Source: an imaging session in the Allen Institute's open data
# Inhibitory cells in a novice mouse's visual cortex pulse with the body and steadily report a still picture

A mouse that is learning to report a change on a screen, and has not yet learned to wait, tries the water spout every three or four seconds. In the mouse described here, these tries were accompanied by a pulse of activity in nearly all the inhibitory neurons imaged in primary visual cortex (V1). The screen had not changed, yet the pulse was at least as large as the one evoked when the whole pattern turned through a right angle.

Underneath the pulses, the same cells carried a very steady visual signal. They distinguished one motionless grating from another after it had stood for more than half a minute. They even distinguished, almost without error, two horizontal gratings that should differ only in which bars were black and which white. They kept doing so after the mouse had given up on the task.

## The cells and the task

Cortical inhibitory neurons fall into a few families. Parvalbumin (PV) cells inhibit the cell bodies of excitatory neurons, and somatostatin (SST) cells inhibit their dendrites. VIP cells, named for vasoactive intestinal peptide, mainly inhibit SST cells. Neurogliaform cells, common near the surface, spread a slower inhibition. These types differ systematically in how they follow the animal's state (Bugeon et al., 2022).

Here all the families were labelled together with the calcium indicator jGCaMP8s, in a three-month-old female mouse. A two-photon microscope followed 619 cell bodies for an hour, about 11 times a second. They lay in eight planes 400 µm across, from 38 to 316 µm deep, spanning roughly layers 1 to 3. Activity is given as ΔF/F, the percentage rise in fluorescence over a cell's baseline, after subtracting the glow of surrounding fibres (the neuropil). No cell's molecular type was known.

The head-fixed mouse stood on a wheel, at the first stage of training in which licks earn water. A stationary grating stayed on the screen and, at unpredictable times, switched between vertical and horizontal. A lick within a second was rewarded, while a premature lick restarted the wait. There were 262 changes, 19 of them with free water, among four gratings, two of each orientation, 180° apart. In the published protocol the phase of the bars is drawn at random but a black–white edge is always centred on the screen (Groblewski et al., 2020), so a half turn should swap black and white. That interpretation, and which pair is horizontal, rest on the protocol and on convention, because the images were not available.

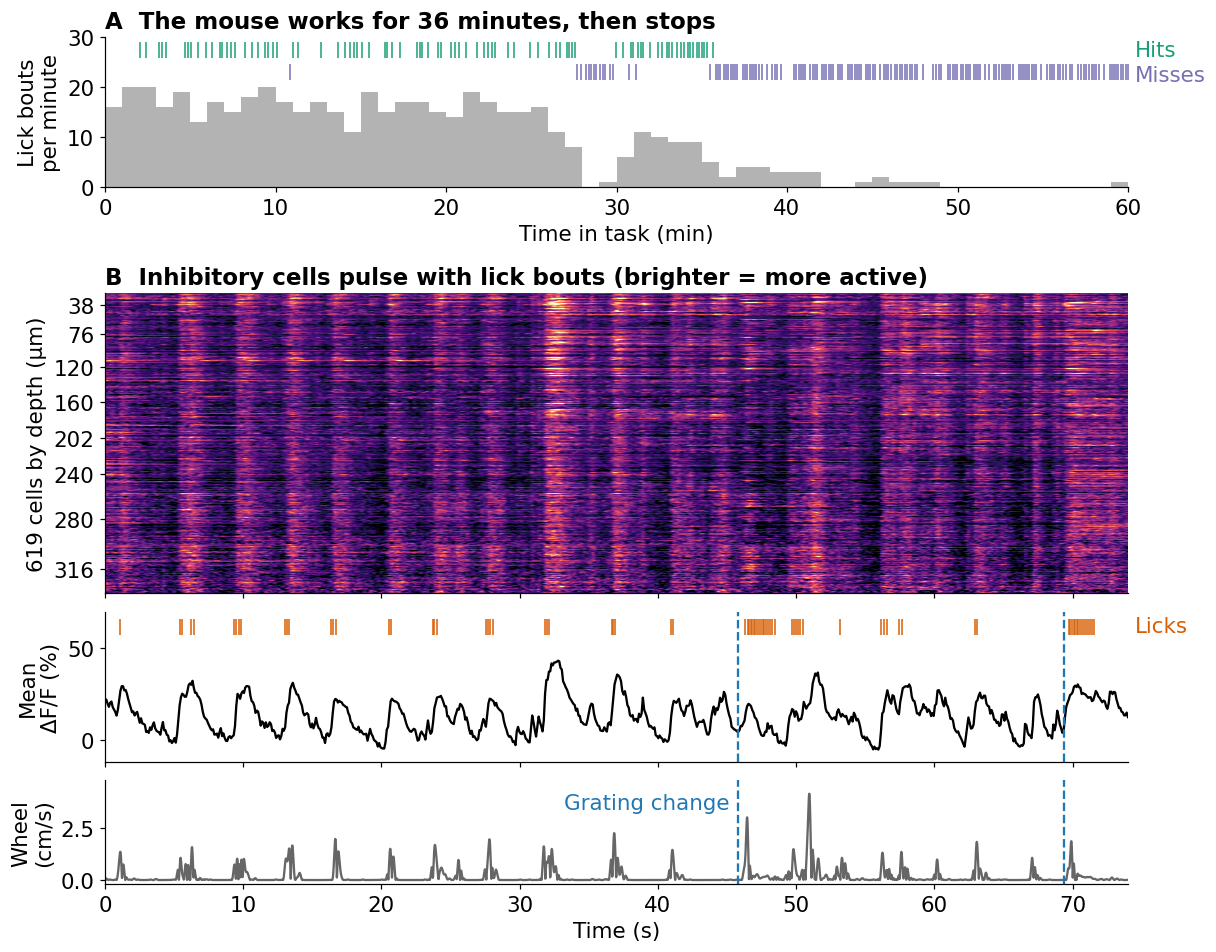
The mouse was attentive but impatient (panel A). For nearly 28 minutes it began a lick bout every 3.6 s (median), and it answered 63 of 64 changes. Its habitual licking alone would have caught about half, so it was using the screen, although it also licked on five of eight sham changes. It paused, resumed, and took its last earned reward in the 36th minute. It then ignored all 139 remaining test changes. It hardly ran, sustaining more than 5 cm/s for only 0.5% of the hour.

## 1. Nearly all the inhibitory cells pulse when the mouse moves

Panel B above shows the cells brightening together at every depth with successive lick bouts. Across 292 premature bouts, well separated from any change, 581 cells (94%) became more active than expected from time-shifted comparisons, and 11 became less active. A real grating change raised 519 cells (84%), and 512 cells took part in both events.

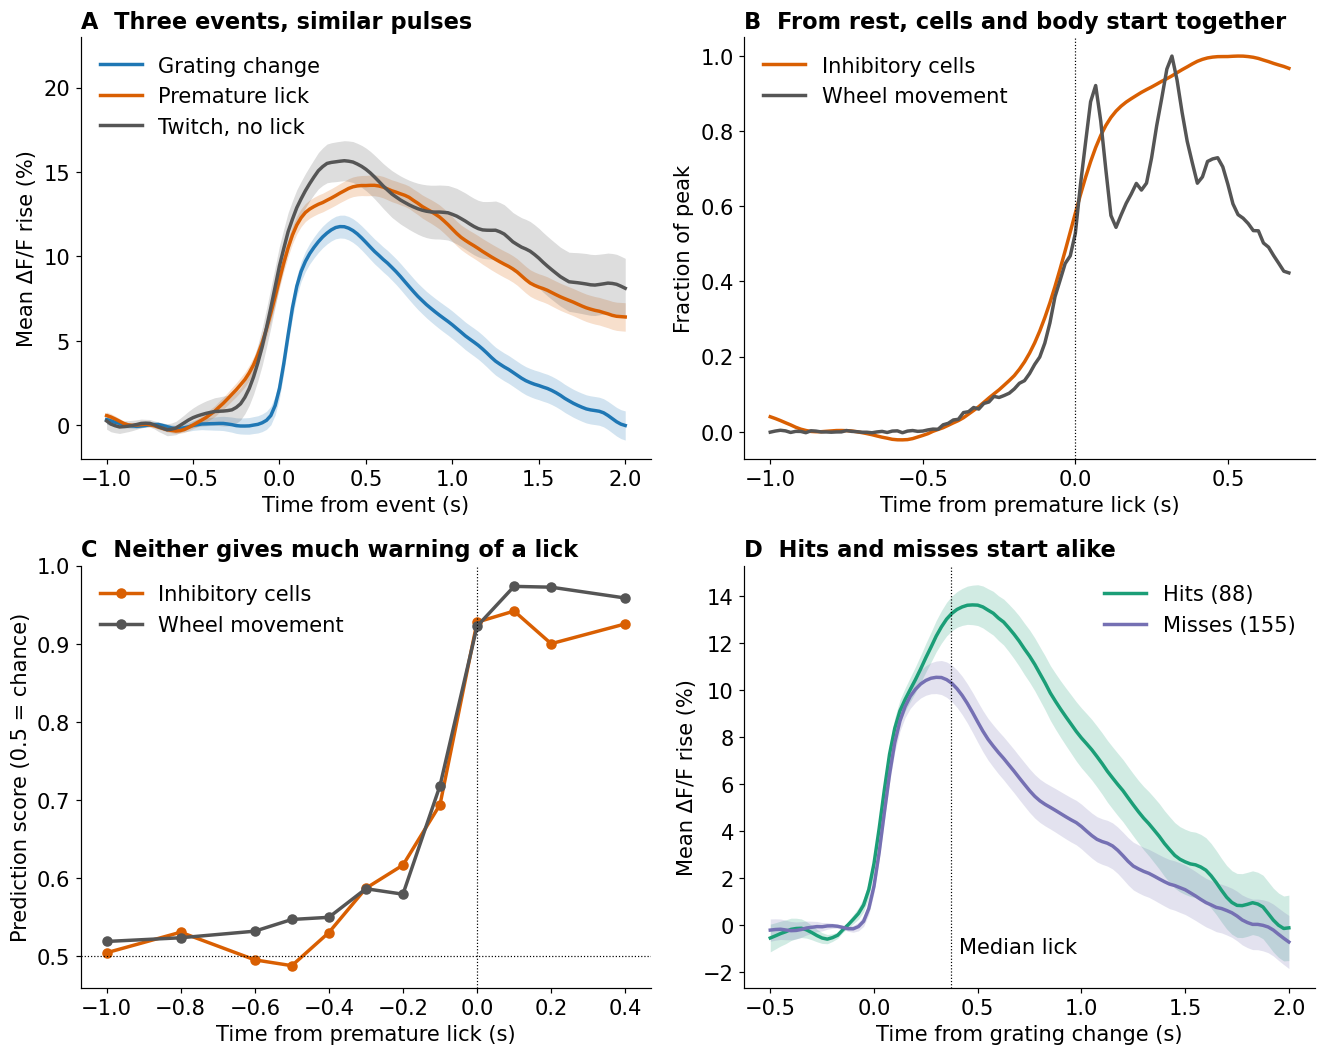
The population's average rise peaked at 14% for a premature lick and 12% for a grating change (panel A). The tongue was not the essential ingredient. Almost every bout came with a twitch of the body, which rocked the wheel to and fro through a median of about 7 mm. On 80 occasions the mouse twitched without licking, mostly after it had stopped working. These twitches brought a 16% pulse, distributed over the cells in much the same way (correlation 0.79).

Over the whole hour, movement uniquely predicted 22% of the average cell's fluctuations in held-out stretches of recording, against about 5% for the gratings and their changes. Movement outweighed the stimulus in 90% of cells, though about three-quarters of its share lay in slow swings lasting many seconds rather than in the brief pulses. Almost all of that prediction came from the wheel, in an animal that a conventional running threshold would have called stationary.

The cells did have a visual response of their own. On 58 ignored changes with the wheel motionless, 274 cells (44%) responded, and the average rise was about 60% of the usual one. The visual and movement pulses also had different compositions. Their overall size could not tell a change from a premature lick, but the pattern across cells did so 93% of the time.

Some of the pulse's apparent universality may be borrowed light, because the neuropil, itself made of inhibitory fibres, pulsed too. Still, 467 cells kept a clear pulse when the neuropil signal was subtracted at full strength. A shift of focus should brighten some cells and dim others, and so fits poorly with such a one-sided effect.

A likely source is a signal broadcast at the start of movement. Cholinergic and noradrenergic axons across the cortex are known to follow whisking and locomotion (Collins et al., 2023). The interneurons could receive that signal directly, or inherit it from neighbouring excitatory cells.

## 2. The pulse starts before the lick, but together with the body

The cells began to rise about a quarter of a second before the tongue touched the spout. Half of them (322) were already elevated between 250 and 90 ms before contact. This could be mistaken for a decision forming in V1, but when the mouse started from rest the wheel began to move at about the same time, and the two rising curves lie almost on top of each other (panel B above).

The cells also gave little advance warning (panel C). On a scale where 0.5 is chance and 1 is perfect, they distinguished an approaching lick from an equally long wait without one at only 0.53 when the lick was 0.4 s away. At 0.1 s before contact they reached 0.69, much like the wheel at 0.72. Both passed 0.9 only at contact. Calcium signals lag spikes, so a small neural lead could be hidden, but there was no strong, long build-up.

Within the pulse the cells kept a consistent order. Among 507 strong responders, the middle 80% reached half their peak between 90 ms before contact and 190 ms after it. Early cells were early again on a separate set of bouts (rank correlation 0.76). The order was unrelated to depth (0.03), giving no sign of a wave travelling up or down through the layers. It more probably reflects differences between intermingled cell types, in their inputs or in how quickly they handle calcium.

## 3. The first response to a change survives the mouse's loss of interest

The population reached half its response about 60 ms after a change, give or take a few tens of milliseconds, and at much the same time in every plane. The first lick on a hit came at a median of 370 ms. Between 50 and 250 ms, the cells responded almost identically on the 88 hits and the 155 misses, rising by 8.7% and 8.2%, each with a standard error of 0.5 (panel D above). Only about 4% of cells differed detectably, although the average rise was smaller, about 6%, on motionless misses.

The responses parted once the mouse acted. Between 0.5 and 1.2 s the rise was 10.5% on hits and 5.6% on misses, and 166 cells were more active on hits. Misses with wheel movement gave 7.0%, and motionless misses about 3%. Movement therefore probably explains a good part of the late difference, although reward may contribute.

Most misses came late in the hour, so this compares a working mouse with one that has quit. The pattern also held in the twelve minutes around the transition, when hits and misses lay close together. The simplest reading is that the visual drive still reached these cells, and that whatever stopped the licking acted elsewhere.

## 4. Deep cells share a preference for one arrangement of the bars

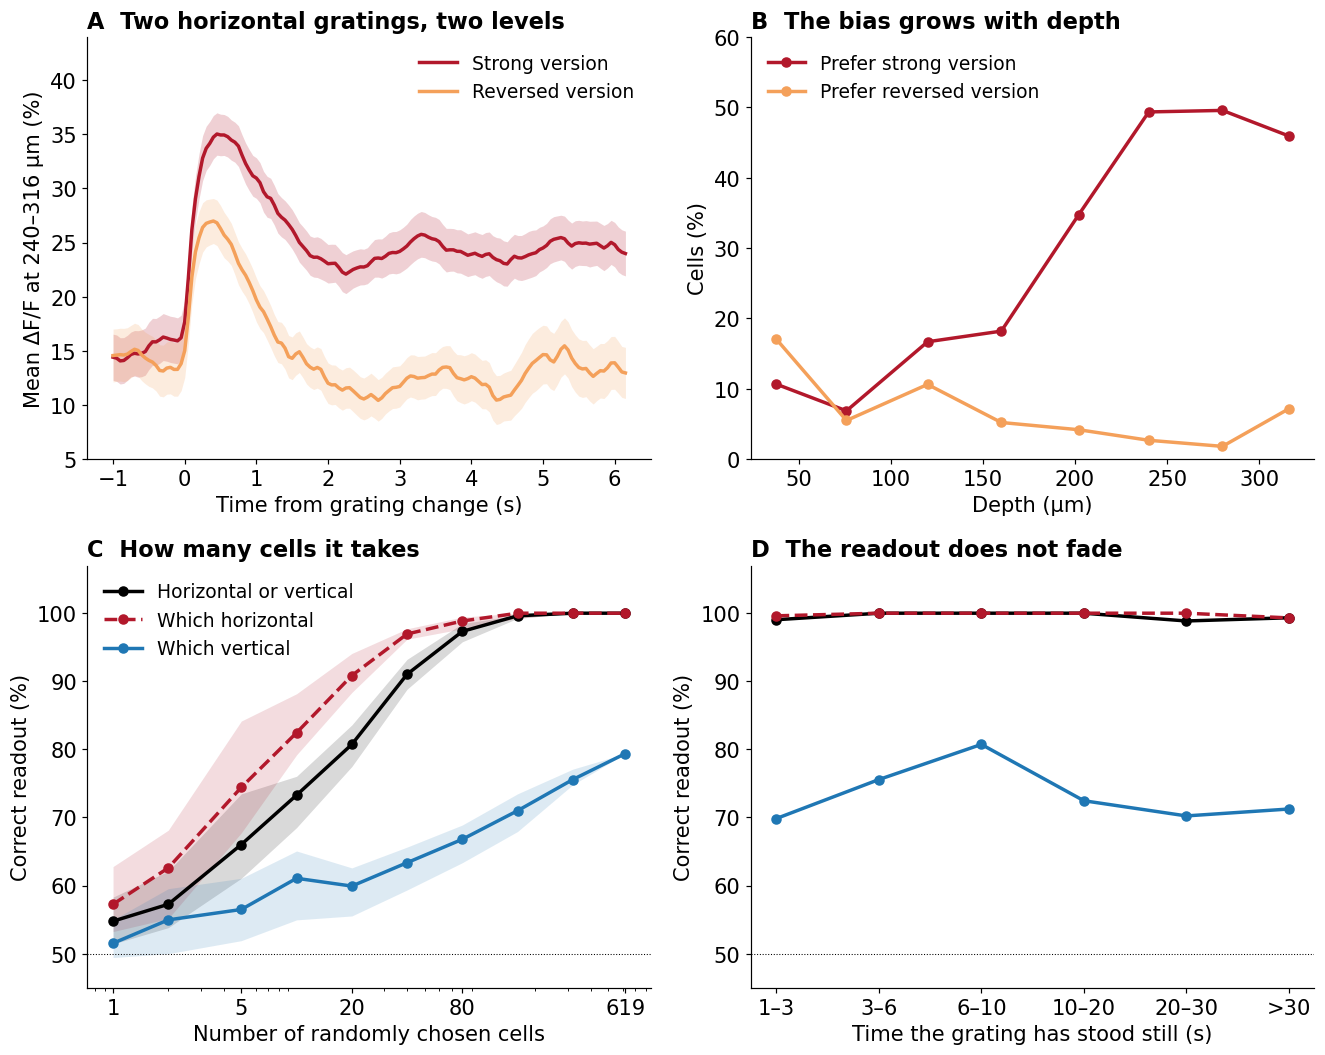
Inhibitory neurons are usually thought to pool many differently tuned neighbours, which should make them fairly indifferent to exactly where the bars fall. These cells were not indifferent. One horizontal grating, here called the strong version, held the cells at 240–316 µm at an average of 24% ΔF/F four to six seconds after it appeared. Its reversed twin held them at 13% (panel A). That lasting gap was about as large as the transient response to a change.

In all, 197 cells preferred the strong version and 37 the reversed one. The imbalance grew with depth (panel B). The strong version was favoured by 13% of cells at 160 µm or shallower and by 48% of cells at 240 µm or deeper. In the topmost plane the two preferences were about equally common.

The mouse moved equally under the two gratings, and the bias survived allowance for movement, licking, elapsed time and stronger neuropil subtraction. Each cell's preference was similar before and after the mouse quit (correlation 0.80). Stray light from the screen would not readily produce opposite preferences among neighbouring cells, or a bias that strengthens with depth.

A probable explanation is that this small patch of cortex views a small part of the screen, so its cells see much the same bar or edge. Mouse V1 also contains domains dominated by responses to light or to dark (Tring et al., 2022). Pooling from such a neighbourhood would preserve a shared bias instead of cancelling it, especially near the thalamic input to layer 4. Receptive fields were not mapped, so whether the cells favoured light, dark or an edge is unknown. The direction of the bias probably belongs to this particular patch.

## 5. The picture stays readable, and more so for horizontal bars

Four to six seconds after a change, when the transient had passed, the population identified the orientation on all 262 held-out presentations. It identified which horizontal grating was showing on all 131. Twenty randomly chosen cells were enough to tell the horizontal pair apart 91% of the time, whereas the same accuracy for orientation took forty, partly because each orientation lumps two different pictures together (panel C above). For these cells, the placement of horizontal bars was at least as conspicuous as the feature the task was about.

The readout did not fade (panel D). The mouse's premature licks sometimes kept one grating on the screen for as long as 83 s. Beyond 30 s, one second of activity still gave the orientation 99% of the time across 18 presentations, and the horizontal version 99% of the time across eight, only two of them reversed. That is far too long for leftover calcium from the onset. Both readouts exceeded 99% while the wheel was motionless, so body movements were not needed to refresh them. Continuing input from the eye is the likely source, and no memory need be invoked.

The two vertical gratings were different. All 619 cells together told them apart only 79% of the time, and about 65% when tested on a separate stretch of the hour, so this code was both weak and unstable. Readouts learned while the mouse worked still gave 99% for orientation and 100% for the horizontal pair after it quit, but fell to 54% for the vertical pair.

Eye movements offer an explanation. Head-fixed mice move their eyes mainly horizontally (Meyer et al., 2020). A sideways shift slides the eye along horizontal bars and leaves their image unchanged, but it carries vertical bars onto new parts of the retina. This is a guess, since eye position was not available, and the receptive fields might simply have been poorly placed for the vertical pair.

If that geometry is right, it also argues against the movement pulse being merely a visual response to eye movements, because vertical bars should then give the larger pulse. They gave an average rise of 11% against 14% for horizontal bars, a difference that was not reliable.

## 6. Superficial cells surge while change-sensitive cells fall back

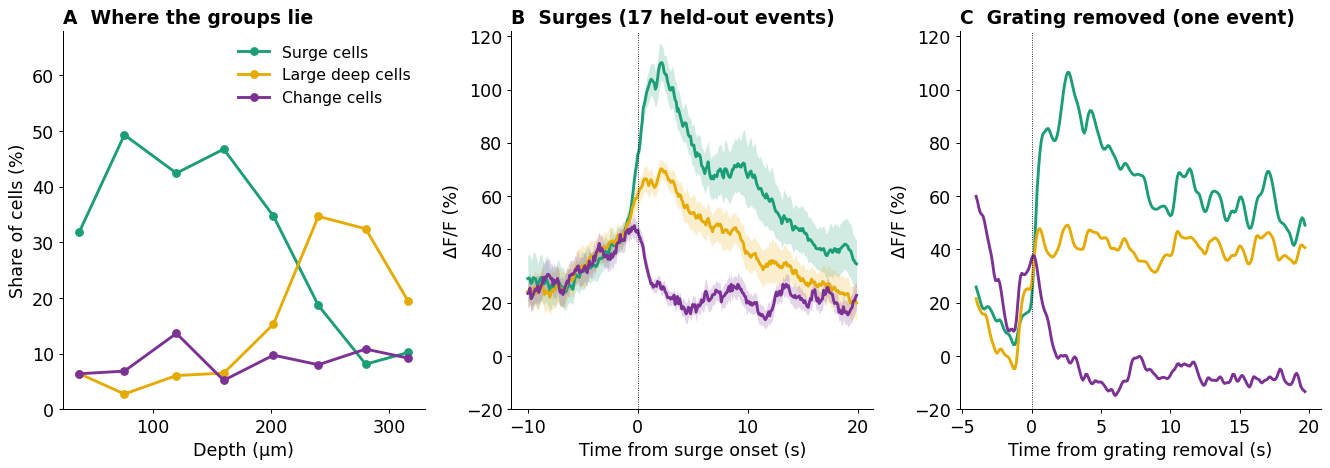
The cells formed a continuum, but three recognisable groups emerged from their shared fluctuations in the first half hour. The remaining 285 cells fitted none of the three.

The 173 "surge cells" were about 12 µm across and mostly superficial (panel A). They made up 44% of cells down to 160 µm but only 12% from 240 µm on. They barely noticed a grating change when the mouse was still, rising by 0.6%, and they joined the lick pulse about 100 ms later than other cells.

The 106 "large deep cells", about 16 µm across, followed both movement and the standing picture. Two-thirds of them preferred the strong horizontal grating. Size largely went with depth, and in most planes both groups were within about 1 µm of their neighbours. The 55 "change cells" were scattered through all depths and rose by 26% at a change even in a motionless mouse.

About 40 times, the surge cells rose together to a typical peak of about 130% ΔF/F. These episodes lasted a median of 8 s, and up to 38 s, filling a tenth of the session. Nearly all came with restless shuffling on the wheel, typically with a net forward speed of only 0.5 cm/s.

The 17 surges of the second half hour, which were not used to assign cells to groups, followed a clear sequence (panel B). All three groups first climbed together. Then, as the surge cells took off, the change cells fell within a few seconds from 47% to 21%, their average for the hour, although the mouse kept moving. They fell in 16 of the 17 surges, and also fell, though much less, without neuropil subtraction.

This resembles the known mutual antagonism between VIP and SST cells, which prefer weak and strong visual contrast respectively (Millman et al., 2020). On that reading, the surge cells include VIP cells, perhaps mixed with neurogliaform cells, and the change cells are SST cells. The large deep cells would be candidates for PV cells. One further observation fits. When the task ended and the grating presumably vanished, the surge cells jumped and stayed high while the change cells sank, with the wheel nearly still (panel C). That happened only once, and the surge cells were not similarly high before the task began.

Other results call for caution. The two groups were not simple opposites, for their activity was almost uncorrelated overall. They varied in opposition once stimuli and movement were accounted for, and the change cells were less active during surges than during other movement, but both results depended on neuropil subtraction. The change cells might simply adapt while the surge cells keep rising.

The surge cells also showed no sign of the reward response reported for most VIP cells in an auditory task (Szadai et al., 2022). They rose by 9% after premature licks but dipped by 2–3% after rewarded ones. They dipped similarly after ignored, unrewarded changes, however. The dip therefore probably belongs to the grating change, which preceded every reward and may have masked such a response. The cell-type assignments remain guesses.

## What this session suggests

In this one mouse, the inhibitory population combined a brief, nearly universal pulse with small movements, a steady and depth-dependent report of the picture, and slow surges that shifted activity toward superficial cells. Because the novice licked rhythmically, the inhibitory cells of its visual cortex pulsed to the rhythm of its own impatience. If the pulses follow the body, they should become rarer as a mouse learns to wait, which could look like a learned change in the cortex even if the circuit stayed the same.

One session cannot test that prediction. Excitatory cells and the pupil were not observed, so the effect of the pulses on cortical output, and the separate roles of movement and arousal, remain open. Some cells may also have appeared in two planes, though removing every candidate left the responding fractions unchanged.

